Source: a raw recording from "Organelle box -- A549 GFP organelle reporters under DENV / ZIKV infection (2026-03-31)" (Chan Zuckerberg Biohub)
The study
Live A549 human lung adenocarcinoma cells, each well carrying one GFP-tagged organelle marker, are imaged in 3D every 6 h on a spinning-disk confocal, either uninfected (two wells), infected with Dengue virus or infected with Zika virus. The collection allows organelles to be compared across these conditions.

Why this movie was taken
It is one field of an uninfected control well (A5), one of 18 control fields with this marker, and was not chosen for what it shows. Left: GFP-tagged CLTA, marking clathrin-coated vesicles, as a maximum projection that may not span the cells' whole depth (gamma 0.7; the brightest parts can saturate). Right: label-free phase, one plane of a volume reconstructed from brightfield. Scale 0.352 µm per pixel, so each panel is about 210 µm wide. There are four frames, at 0, 6, 12 and 18 h after the first; frame 3 is listed as having no cells in focus and is shown black. Contrast is fixed; bleaching, drift and focus are not corrected. Cells can move, divide or detach unseen between frames. Fields of one well may overlap and are not independent replicates.

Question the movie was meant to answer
How do the CLTA signal and the cells look over 18 h without virus, as a baseline for the infected wells?

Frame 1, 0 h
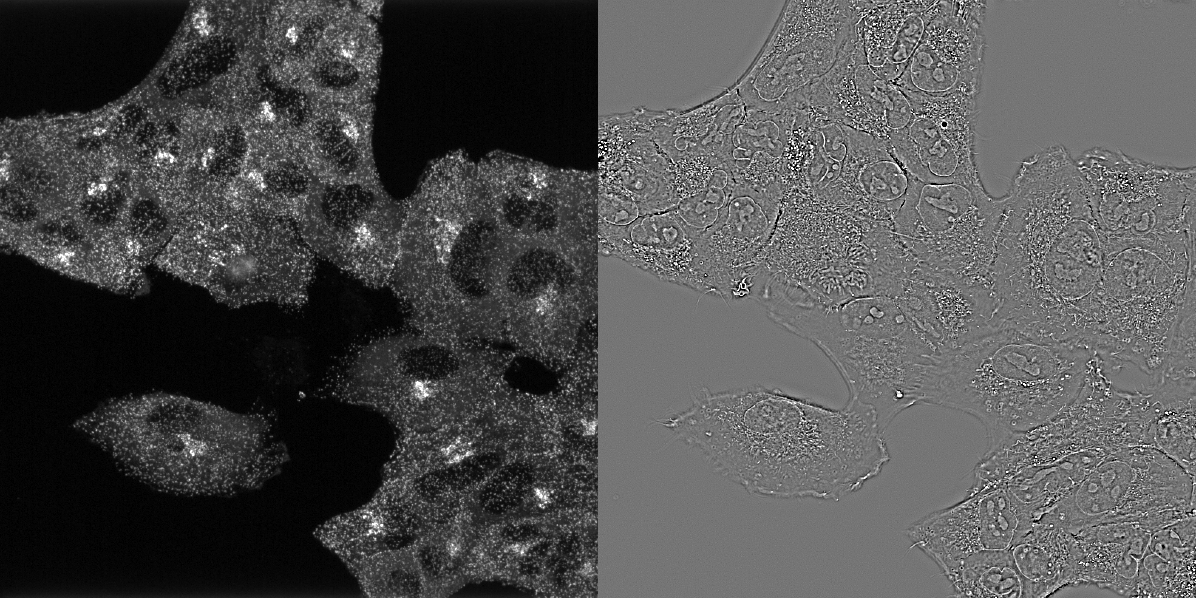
These A549 epithelial cells are running routine clathrin traffic. Clathrin triskelia, which carry light chains such as CLTA, assemble into coats that bud cargo from the plasma membrane and from the trans-Golgi network and endosomes; in other cells, surface pits last about a minute and flat plaques several minutes (PMC2731173). Images 6 h apart therefore sample the steady-state distribution, not single coats. Dengue and Zika commonly enter by clathrin-mediated endocytosis (PMC2592694, PMC6500006), so these uninfected cells set the baseline.

Most cells show both expected pools: CLTA puncta across the cell body out to its margins, probably mostly coated pits, plaques and vesicles, and a dense cluster beside the dark nucleus, probably trans-Golgi and recycling endosomes. The cells form spread, cohesive islands with intact nuclei and nucleoli in phase. A cell standing alone by CLTA keeps the same organisation.

One cell at the island's edge departs from this pattern. It has a diffuse, two-lobed CLTA glow about 9 µm across, scattered bright patches and no nuclear outline; phase instead shows short, finger-like bodies arrayed around the glow, consistent with condensed chromosomes. It is probably in early mitosis, when CLTA is known to concentrate on the spindle (PMC2994903). Beside it, phase shows spread, nucleated cells with only a few per cent of their neighbours' CLTA signal; they probably lack or silence the tag, so darkness there need not mean absent clathrin. Their thin sheet already reaches and touches the apparently lone cell, which is therefore not truly isolated.

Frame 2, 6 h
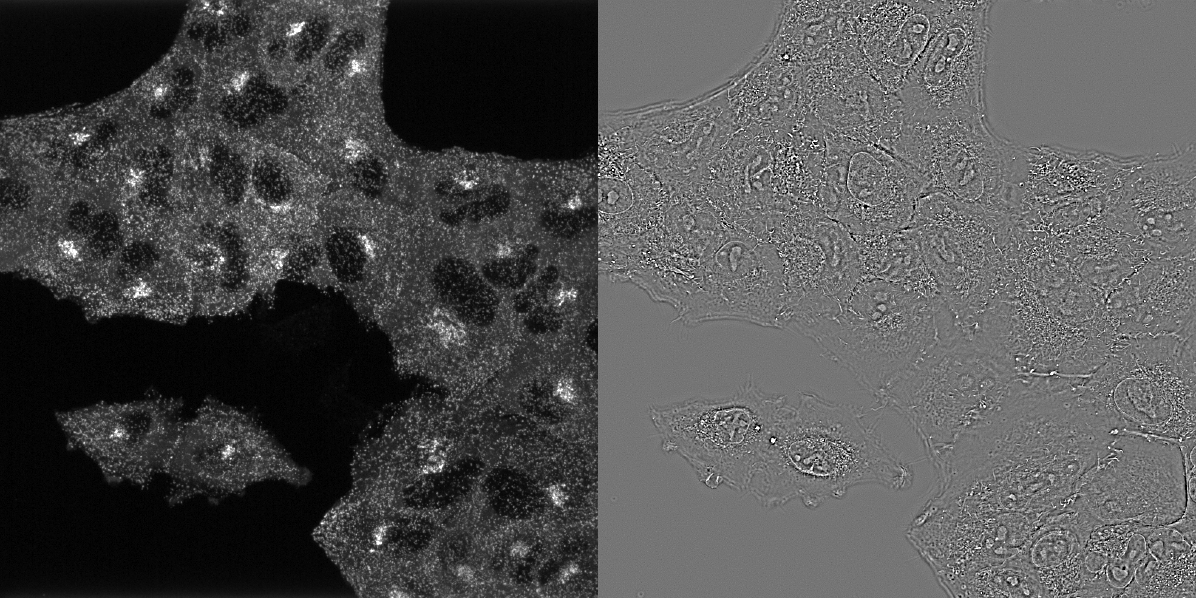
The lone cell has very probably divided: two smaller cells now share roughly its former footprint, each with its own nucleus in phase and its own compact CLTA cluster. In other work, the Golgi and recycling compartments disperse in mitosis and regather beside each daughter nucleus. The two clusters fit that, showing the trafficking centre rebuilt within 6 h. A second cell crawling in is possible but less likely. The phase-dense dots between them could be midbody remnants.

The broad contact with the CLTA-poor neighbours has gone: phase now shows a narrow cell-free gap crossed only by fine fibres. These could be retraction fibres left as the dividing cell rounded up, or new protrusions.

At the island's edge, the diffuse two-lobed glow is gone and the cells there have ordinary nuclei with CLTA clusters. This fits completed mitosis, though the daughters cannot be traced.

The island's cells have also spread and rearranged, filling the notch between its lobes, while puncta and juxtanuclear clusters keep their usual arrangement and nearly the same brightness. CLTA-poor cells persist beside the gap, still spread and nucleated in phase, supporting a lasting lack of tag rather than ill health.

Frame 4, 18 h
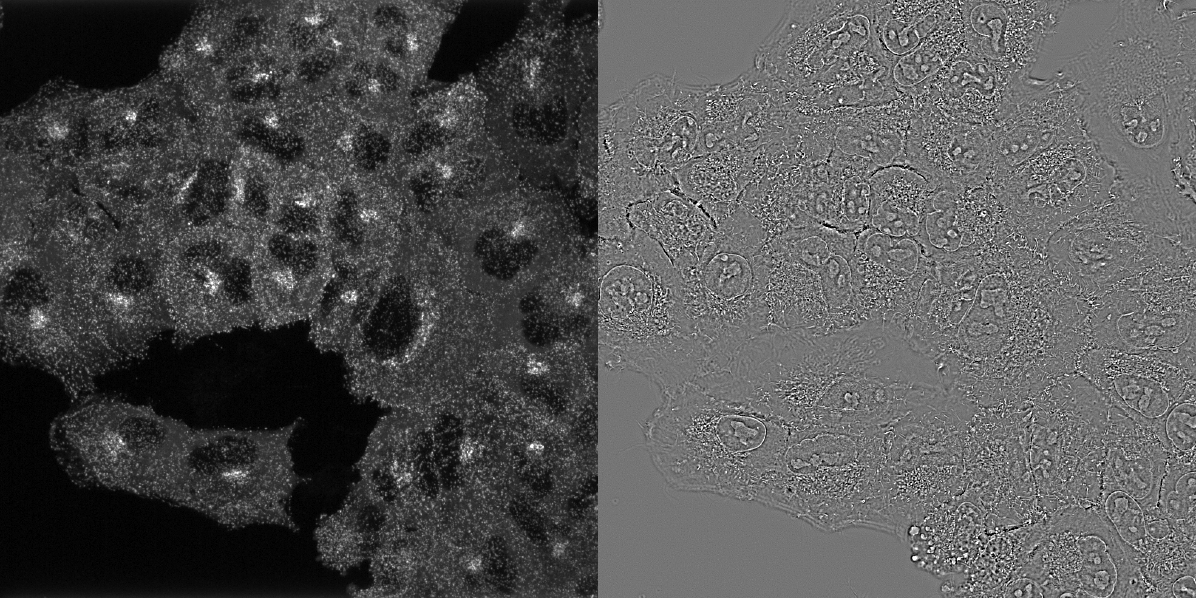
The uninfected epithelium has kept expanding, and its cells have closed much of their free space while keeping both clathrin pools; CLTA-positive cells now cover about three quarters of the field, against somewhat under three fifths at the start. They occupy most of the former gap between the island's lobes. Some there are broad, with sparser puncta and roughly half the island's CLTA signal, consistent with thin spreading or lower tag expression. Nuclei are more closely packed in parts of the island, so division probably contributed alongside migration, but the missing 12 h view prevents tracing.

The juxtanuclear clusters are still present but dimmer: the brightest stand about a quarter less above their surroundings than at 0 h, while the general CLTA level is only about a tenth lower. Bleaching alone should dim both alike, so thinner cells, looser clusters or sampled depth probably contribute.

The probable daughter pair has enlarged, and each cell keeps its cluster. The pair still looks isolated by CLTA, yet phase shows nucleated, CLTA-poor cells filling the space between it and the island. They have probably advanced, restoring the contact the lone cell had at 0 h. Dark space in CLTA is therefore not always cell-free.

One cell with a large nucleus (about 23 by 16 µm) carries its CLTA cluster as a crescent along the nuclear edge, probably an extended trans-Golgi/endosomal array. At the island's free margin, a granular cell with round, bleb-like bodies may be stressed or dying, so such cells can occur without virus.

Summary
These A549 cells continually assemble clathrin coats at the plasma membrane, trans-Golgi and endosomes. CLTA marks the standing population: scattered puncta, probably mostly coated pits, plaques and vesicles, and a juxtanuclear cluster, probably trans-Golgi and recycling endosomes. Individual coats turn over far faster than the 6 h sampling.

At 0 h most cells in the cohesive islands showed both pools. One edge cell had a diffuse, two-lobed signal suggesting mitosis. Another cell looked alone by CLTA, though in phase a CLTA-poor sheet touched it. By 6 h the two-lobed pattern had gone, and two smaller cells, each with its own cluster, occupied the lone cell's place, so it had very probably divided and each daughter had rebuilt its trafficking centre. Only fine fibres then crossed to the CLTA-poor cells. The island had also filled a notch in its margin. The 12 h view is missing. By 18 h cells had entered much of the open space, through spreading, migration and probably division, and the pair had enlarged. Nucleated CLTA-poor cells again joined the pair to the island.

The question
The movie answers it partly. At 0, 6 and 18 h, most uninfected cells keep peripheral CLTA puncta, a juxtanuclear cluster and intact nuclei while the layer fills in, CLTA-positive cover rising from somewhat under three fifths to about three quarters of the field. Neither pool is visibly lost across the field. The baseline also includes CLTA-poor cells (all three frames), a possible mitosis (0 h), a crescent-shaped cluster and a possibly dying cell (18 h), none of which should be taken as virus-specific. Crescents and a bleb-bearing granular cell also appear in other control fields.

The baseline is not constant in brightness. By 18 h the brightest clusters stood at least a quarter less above their surroundings, while the general CLTA level fell about a tenth. Three other control fields, from both uninfected wells, showed the same direction, with cluster falls of roughly 28 to 35%. Cell thinning, looser clusters, sampled depth and bleaching could each contribute, so a dimmer cluster at 18 h in an infected well is not by itself a viral effect. One field with three usable times cannot set normal variation, measure endocytosis or show a viral difference.

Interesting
1. CLTA-poor cells persist, lose broad contact with the dividing cell's place at 6 h and fill the space beside the probable daughters at 18 h. Confidence is high that they have little tag signal (a few per cent of neighbours), moderate that they are the same lineage. They probably lack or silence the tag. Staining for total clathrin and GFP, with a transferrin uptake assay, would separate this from real clathrin loss.

2. At 18 h, one cell with a large nucleus has a crescent of CLTA along it instead of a compact cluster. The crescent is clear; its cause is not. Similarly large nuclei were present earlier. Polyploidy, cell-cycle stage or Golgi extension could each explain it. DNA content, TGN46, Rab11 and centrosome staining would test these.

3. The lone cell's probable daughters both have compact clusters by 6 h, and the two-lobed glow at 0 h may be spindle-bound clathrin; finger-like bodies around it in phase fit condensed chromosomes. Confidence is fairly high for the division, moderate to fairly high for mitosis in the edge cell. Imaging every few minutes with DNA, tubulin and Golgi markers could confirm both and time cluster recovery.

